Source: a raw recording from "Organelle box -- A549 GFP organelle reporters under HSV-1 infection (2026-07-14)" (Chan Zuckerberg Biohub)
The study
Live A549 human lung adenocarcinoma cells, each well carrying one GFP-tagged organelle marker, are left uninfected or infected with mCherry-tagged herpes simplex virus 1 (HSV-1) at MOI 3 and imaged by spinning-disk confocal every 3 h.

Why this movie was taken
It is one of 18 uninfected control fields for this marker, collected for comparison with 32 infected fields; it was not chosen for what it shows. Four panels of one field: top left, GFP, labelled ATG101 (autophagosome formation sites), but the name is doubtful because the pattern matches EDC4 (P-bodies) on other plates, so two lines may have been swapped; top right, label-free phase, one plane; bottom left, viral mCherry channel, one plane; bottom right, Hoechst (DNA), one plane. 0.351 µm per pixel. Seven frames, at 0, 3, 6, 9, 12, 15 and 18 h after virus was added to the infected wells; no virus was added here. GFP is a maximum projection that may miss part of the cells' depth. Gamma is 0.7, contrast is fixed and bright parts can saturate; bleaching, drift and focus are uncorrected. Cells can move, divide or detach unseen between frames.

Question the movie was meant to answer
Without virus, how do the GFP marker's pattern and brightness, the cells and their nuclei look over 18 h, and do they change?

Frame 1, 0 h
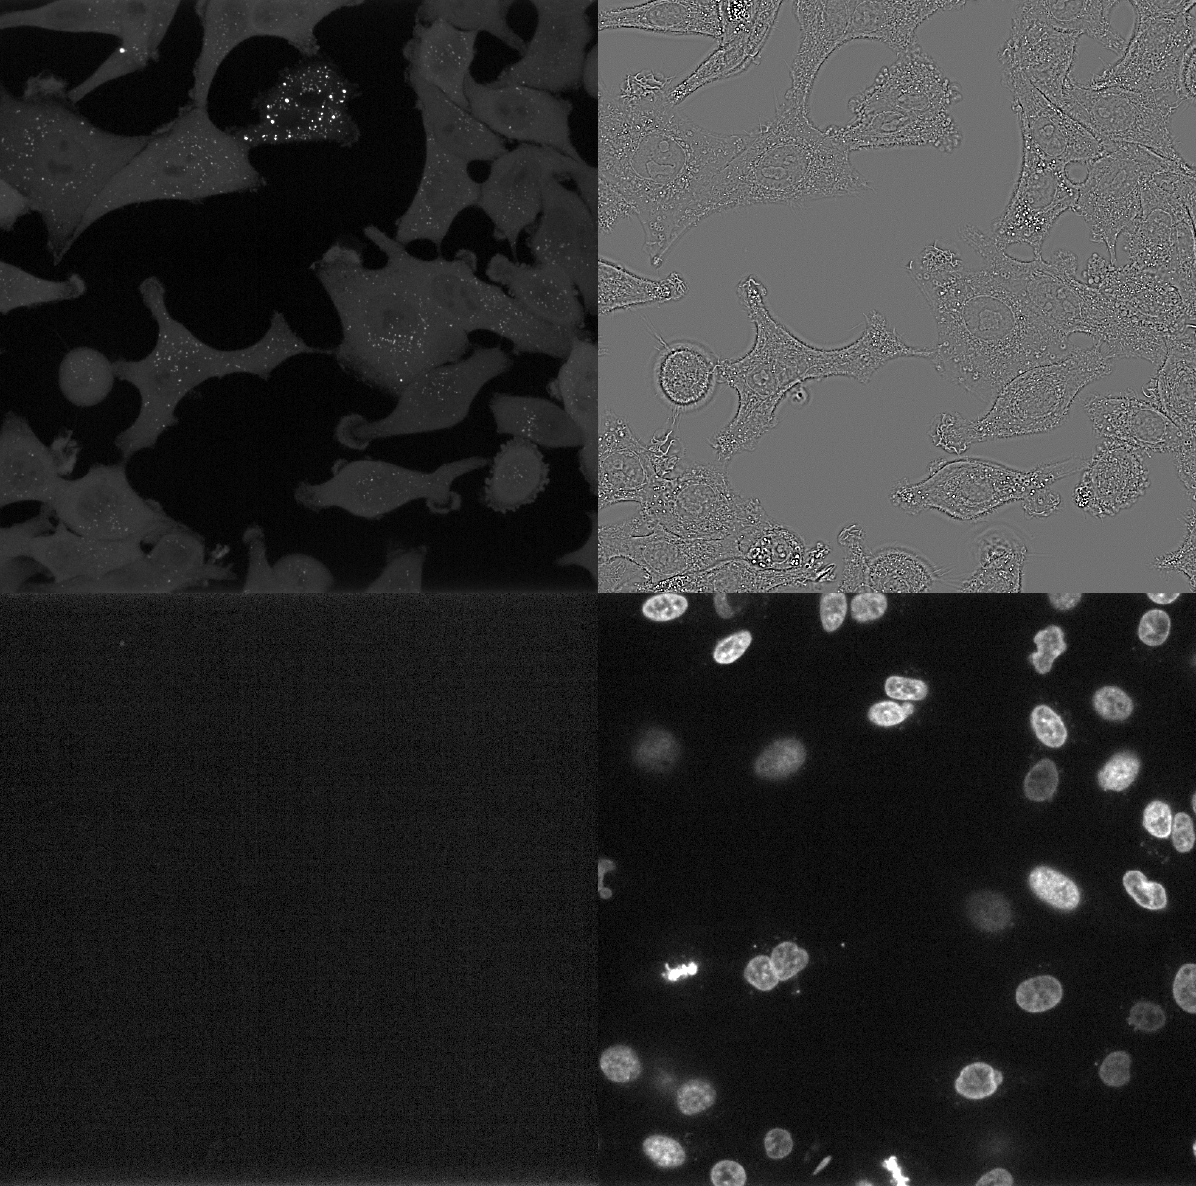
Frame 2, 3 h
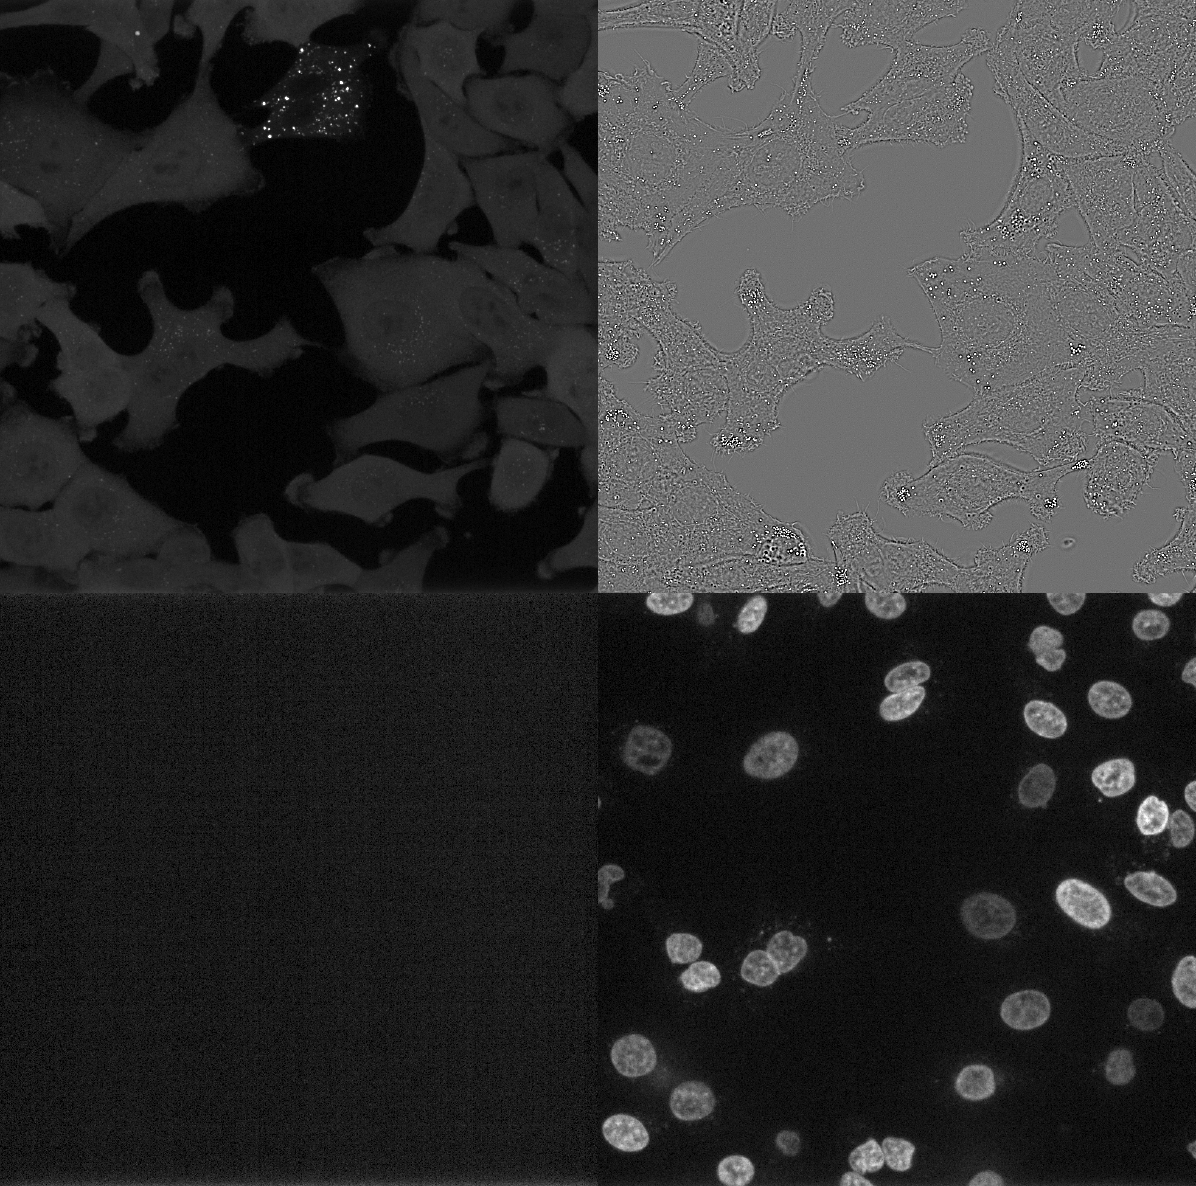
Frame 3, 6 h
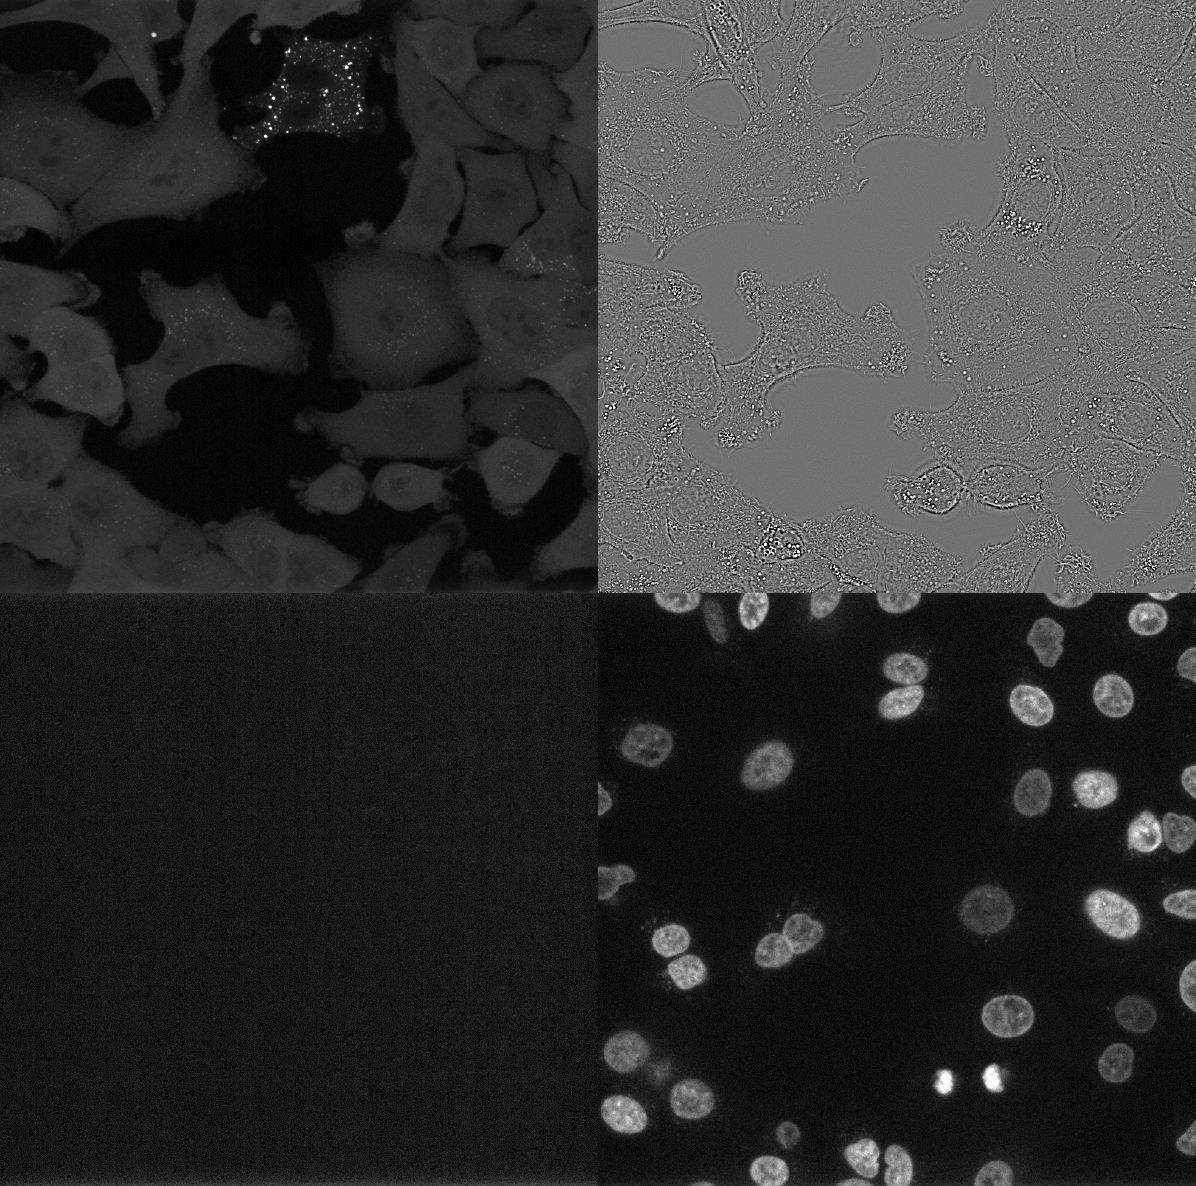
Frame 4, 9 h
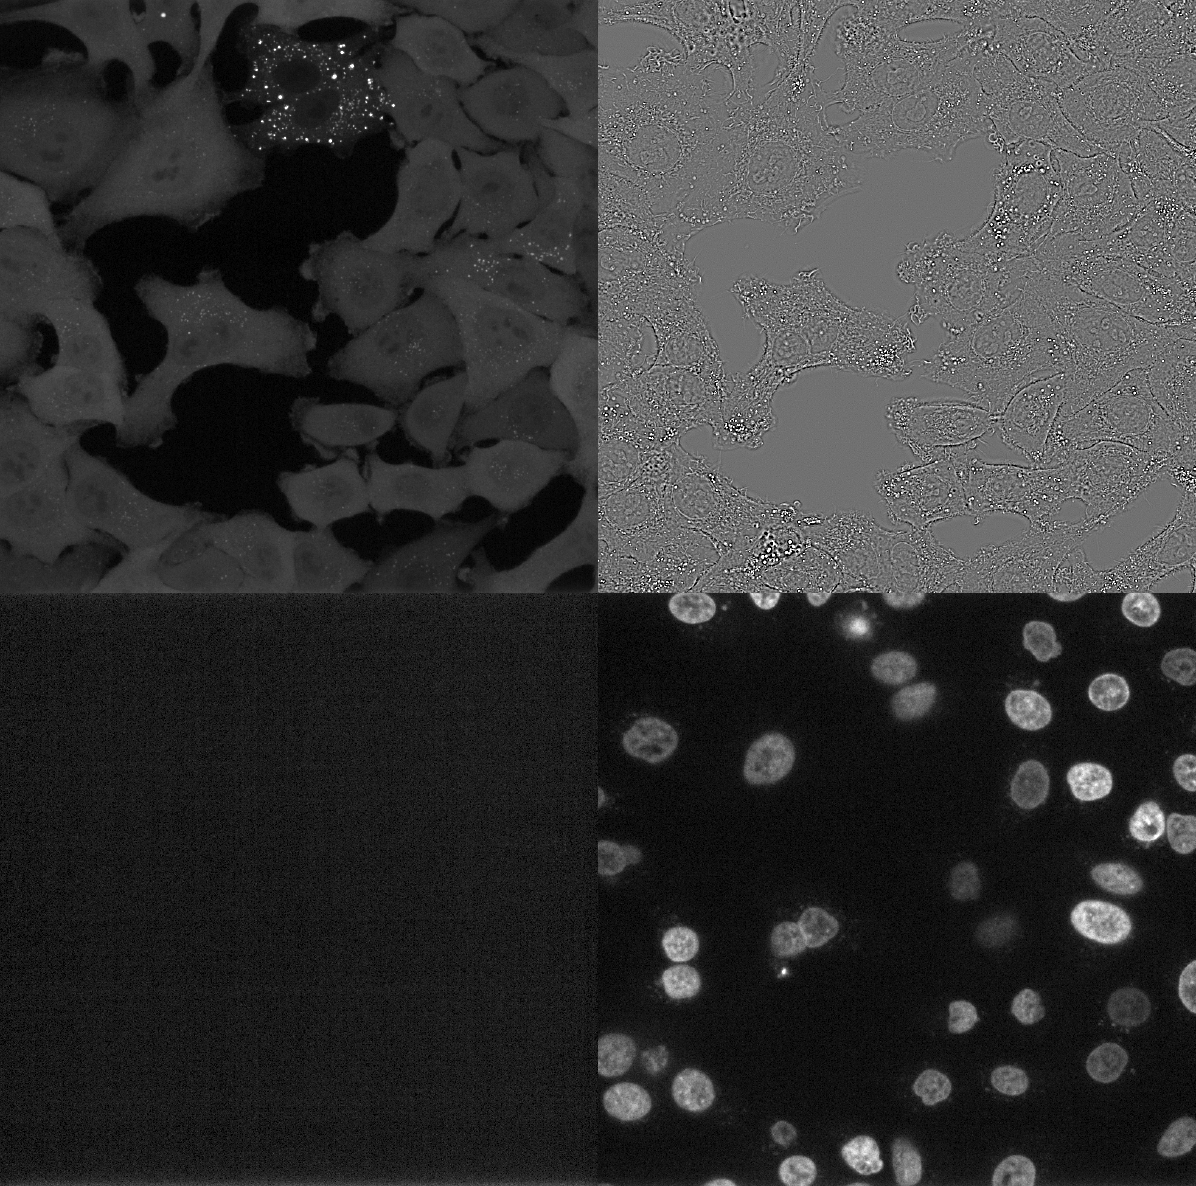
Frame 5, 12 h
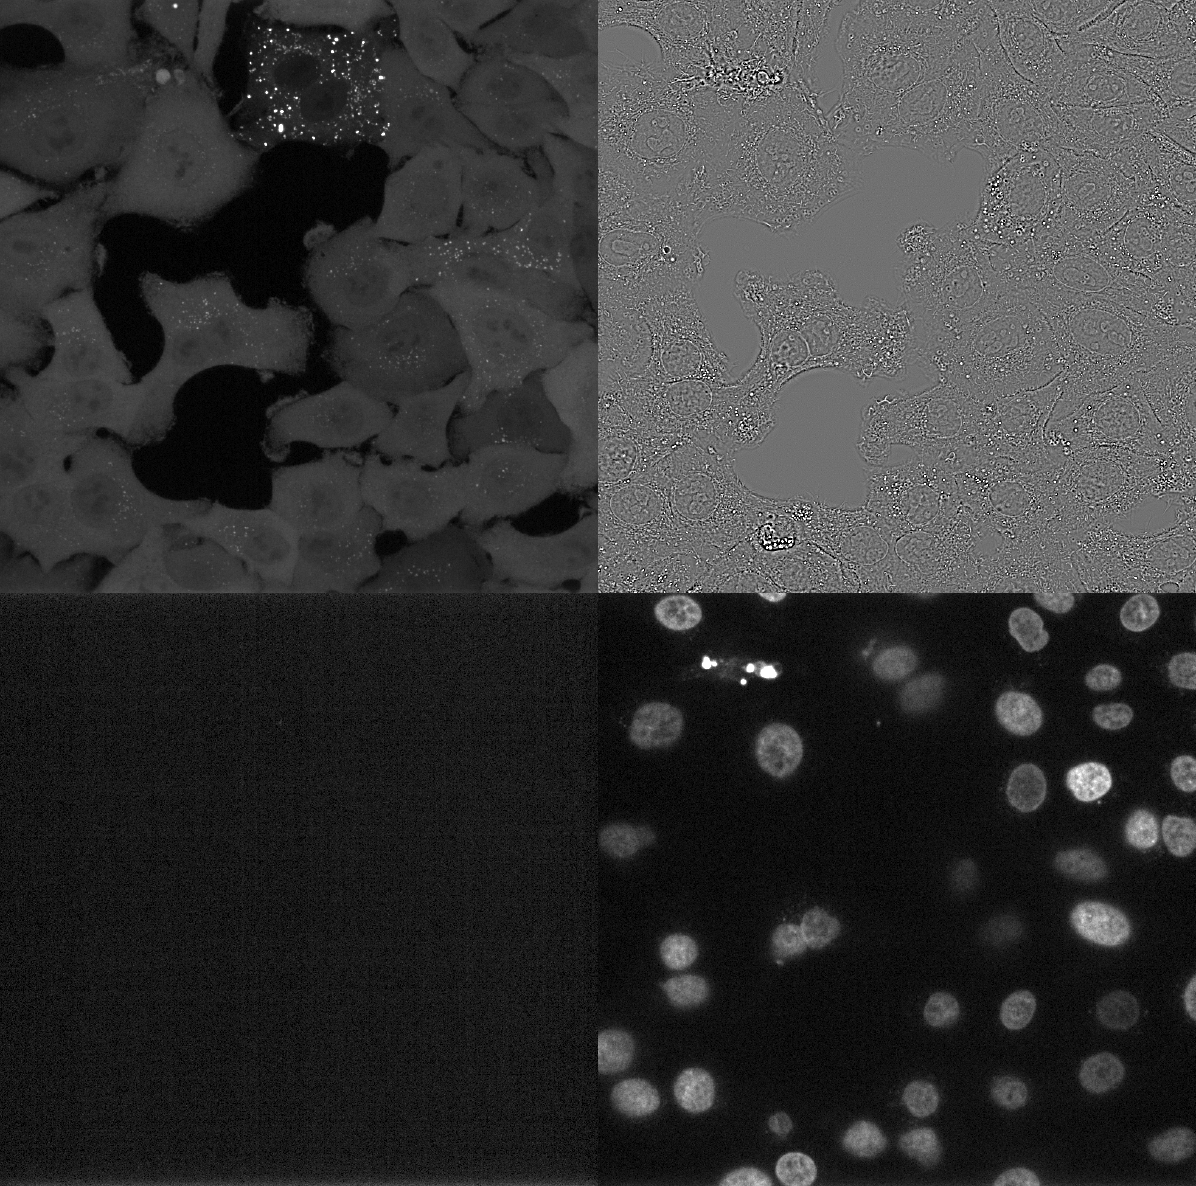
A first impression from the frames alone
One probably binucleate cell keeps many large GFP puncta for 18 h, with a depleted diffuse pool. This cell holds far more and larger puncta than any neighbour in every frame. It kept them through the 0 to 3 h loss that cleared most cells, and their number roughly doubled by 9 h and then levelled. The earlier measurement that its cytoplasm between puncta is about half as bright as in other cells argues against simple overexpression and for a shifted condensed/soluble balance. Stalled autophagosome sites, hyper-stable P-bodies or tagged-protein aggregates are all guesses. Its two nuclei suggest a link with failed cytokinesis, but the star-shaped cell, also apparently binucleate, lacks the phenotype, so two nuclei alone are not sufficient.

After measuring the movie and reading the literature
One cell keeps large puncta and dim background
One apparently two-nucleus cell among about 40 in its field kept large green dots and an unusually dim background for 18 hours; no other cell in four uninfected fields did so, and a stray or variant reporter cell is the likeliest but untested cause.

What cannot be tested comes first: no genotype, co-marker, line history or FRAP is available, so neither the identity of the puncta nor the cause is shown.

What is seen is one cell. In four control fields, 15 of 1,251 nucleus readings combine a large punctate share with dim cytoplasm; 14 are this cell's two nuclei in all seven frames and one is a body beside it. Its 50-120 puncta are two to six times the median area of others, and hold 27-39% of its GFP against about 1% or less elsewhere. From 0 to 3 h the rest of the field fell from 280 to 31 detected puncta and this cell went from 50 to 58. That contrast survives every threshold, although at the lowest the rest fell only from 945 to 497. The doubling of puncta matches a 2.5-fold gain in area.

The new detail is its nuclei. From 3 h they are the two lowest of 40-47 for nuclear/cytoplasmic GFP in six of six frames, but not at 0 h, when the cell was compact. A simple halving of one diffuse pool would not predict this.

Over-expression is not excluded as firmly as the first reader thought. GFP per pixel is 0.77-0.97 of the rest, but total GFP reaches about 2.1 times the rest per nucleus, with saturation hiding more. It was about 1.1 times at 0 h, when the phenotype was already full.

Elsewhere, none of three other control fields has such a cell. Infected D_3_6 has two adjacent single-nucleus cells that match on puncta and dim cytoplasm in four of six frames, but lack nuclear depletion and drop out at 12-15 h. Infected C_3_2 has one intensely membrane-bright cell that resembles a different listed line. From these I infer, at about 60%, a stray or variant cell. The membrane-bright cell has another pattern in another well, so it supports mixing only indirectly.

Could processing produce this? GFP is a maximum projection: it mixes cytoplasm above and below into nuclear readings, favours bright puncta and may miss depth. It can alter ratios, and probably blurs those of compact cells, as at 0 h and in D_3_6. It cannot readily make one cell differ from touching neighbours in seven frames. Gamma and saturation make totals approximate; no averaging over cells was used. Hoechst coincidence is no greater than for shifted positions, but lacks a working positive control.

The nearest paper opened, PMC3534667, reports about 4-7 P-bodies per cell, varying with cell cycle. PMC9987799 shows EDC4 in cytoplasmic dots. Left as new is this single-cell combination. Checking the parent cultures and genotyping such cells would decide.

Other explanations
1. Same protein, shifted condensed/soluble balance as a cell state (stable P-bodies or stalled autophagosome sites), about 20%. For: mean GFP per pixel 0.77-0.97 of the rest with the diffuse pool halved. Against: disproportionate nuclear depletion. Needs FRAP and co-markers; cannot be run.
2. Tagged-protein aggregates, about 10%. For: large, round, saturated, persistent. Against: many, evenly spread; the cell spreads normally. Turnover cannot be measured at 3 h.
3. Higher expression driving condensation, about 5%. For: total GFP up to 2.1 times the rest per nucleus-cell, with saturation hiding more. Against: about 1.1 times at 0 h, when the phenotype is already full, and a lower diffuse pool.
4. Binucleation as cause, under 5%. One binucleate example only; the two D_3_6 cells have one nucleus each but are only a partial match. The first reader's binucleate star-shaped cell was not re-measured.
5. Autofluorescent lysosomes or debris, about 3%. Puncta outside nuclei coincide with Hoechst no more than shifted copies do (z -1.9 to 1.8 in seven frames). This negative has no working positive control: the same test could not be run on the Hoechst-dotted B_3_4 edge cell, where bright nuclei left 0-21 px.
6. Focus, projection or processing, under 2% (see full report).

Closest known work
PMC3534667 (opened, selected passages) is nearest: P-bodies in U2OS, 4±2 per cell in G1 and G1/S, 7±3 in S/G2, with no correlation of number before and after division. Same: cell-to-cell variation in punctate bodies, seen live. Differs: about 50-120 objects here, depleted diffuse and nuclear pools, and an uncertain marker. Left as new: the single-cell combination of many large puncta with a disproportionately dark nucleus.
PMC9987799 (opened, selected passages): EDC4 forms cytoplasmic dots and enters nuclear dots when given a nuclear signal. Compatible with a nucleus-excluded P-body marker; no outlier cells or time course in the passages read.
PMC2246532 (not opened, search result only): calls cell-line cross-contamination common and hard to see by morphology. Not reporter lines.
PMC11098740 (not opened): deliberate pools of tagged clones.

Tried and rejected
Withdrawn from my first version: calling the cause an artefact; using B_3_4 as a positive Hoechst control (the shift test had too few pixels there, and the unshifted measure was also positive, 2.5-4.3, for the main field's ordinary puncta); saying no tracked cell changes state (individual neighbours were not tracked); and treating D_3_6 as a full repeat. Mixed Hoechst results: excess at outlier puncta at 0 h was 1.4 or 4.3 without nuclear masking and -0.04 with masking. B_3_4 edge cell is not a repeat: punctate share 3-5%, normal nuclear ratio. Doubling as new formation: density is flat. Searches on HSV-1 with P-bodies and on ATG101 localisation gave nothing closer.

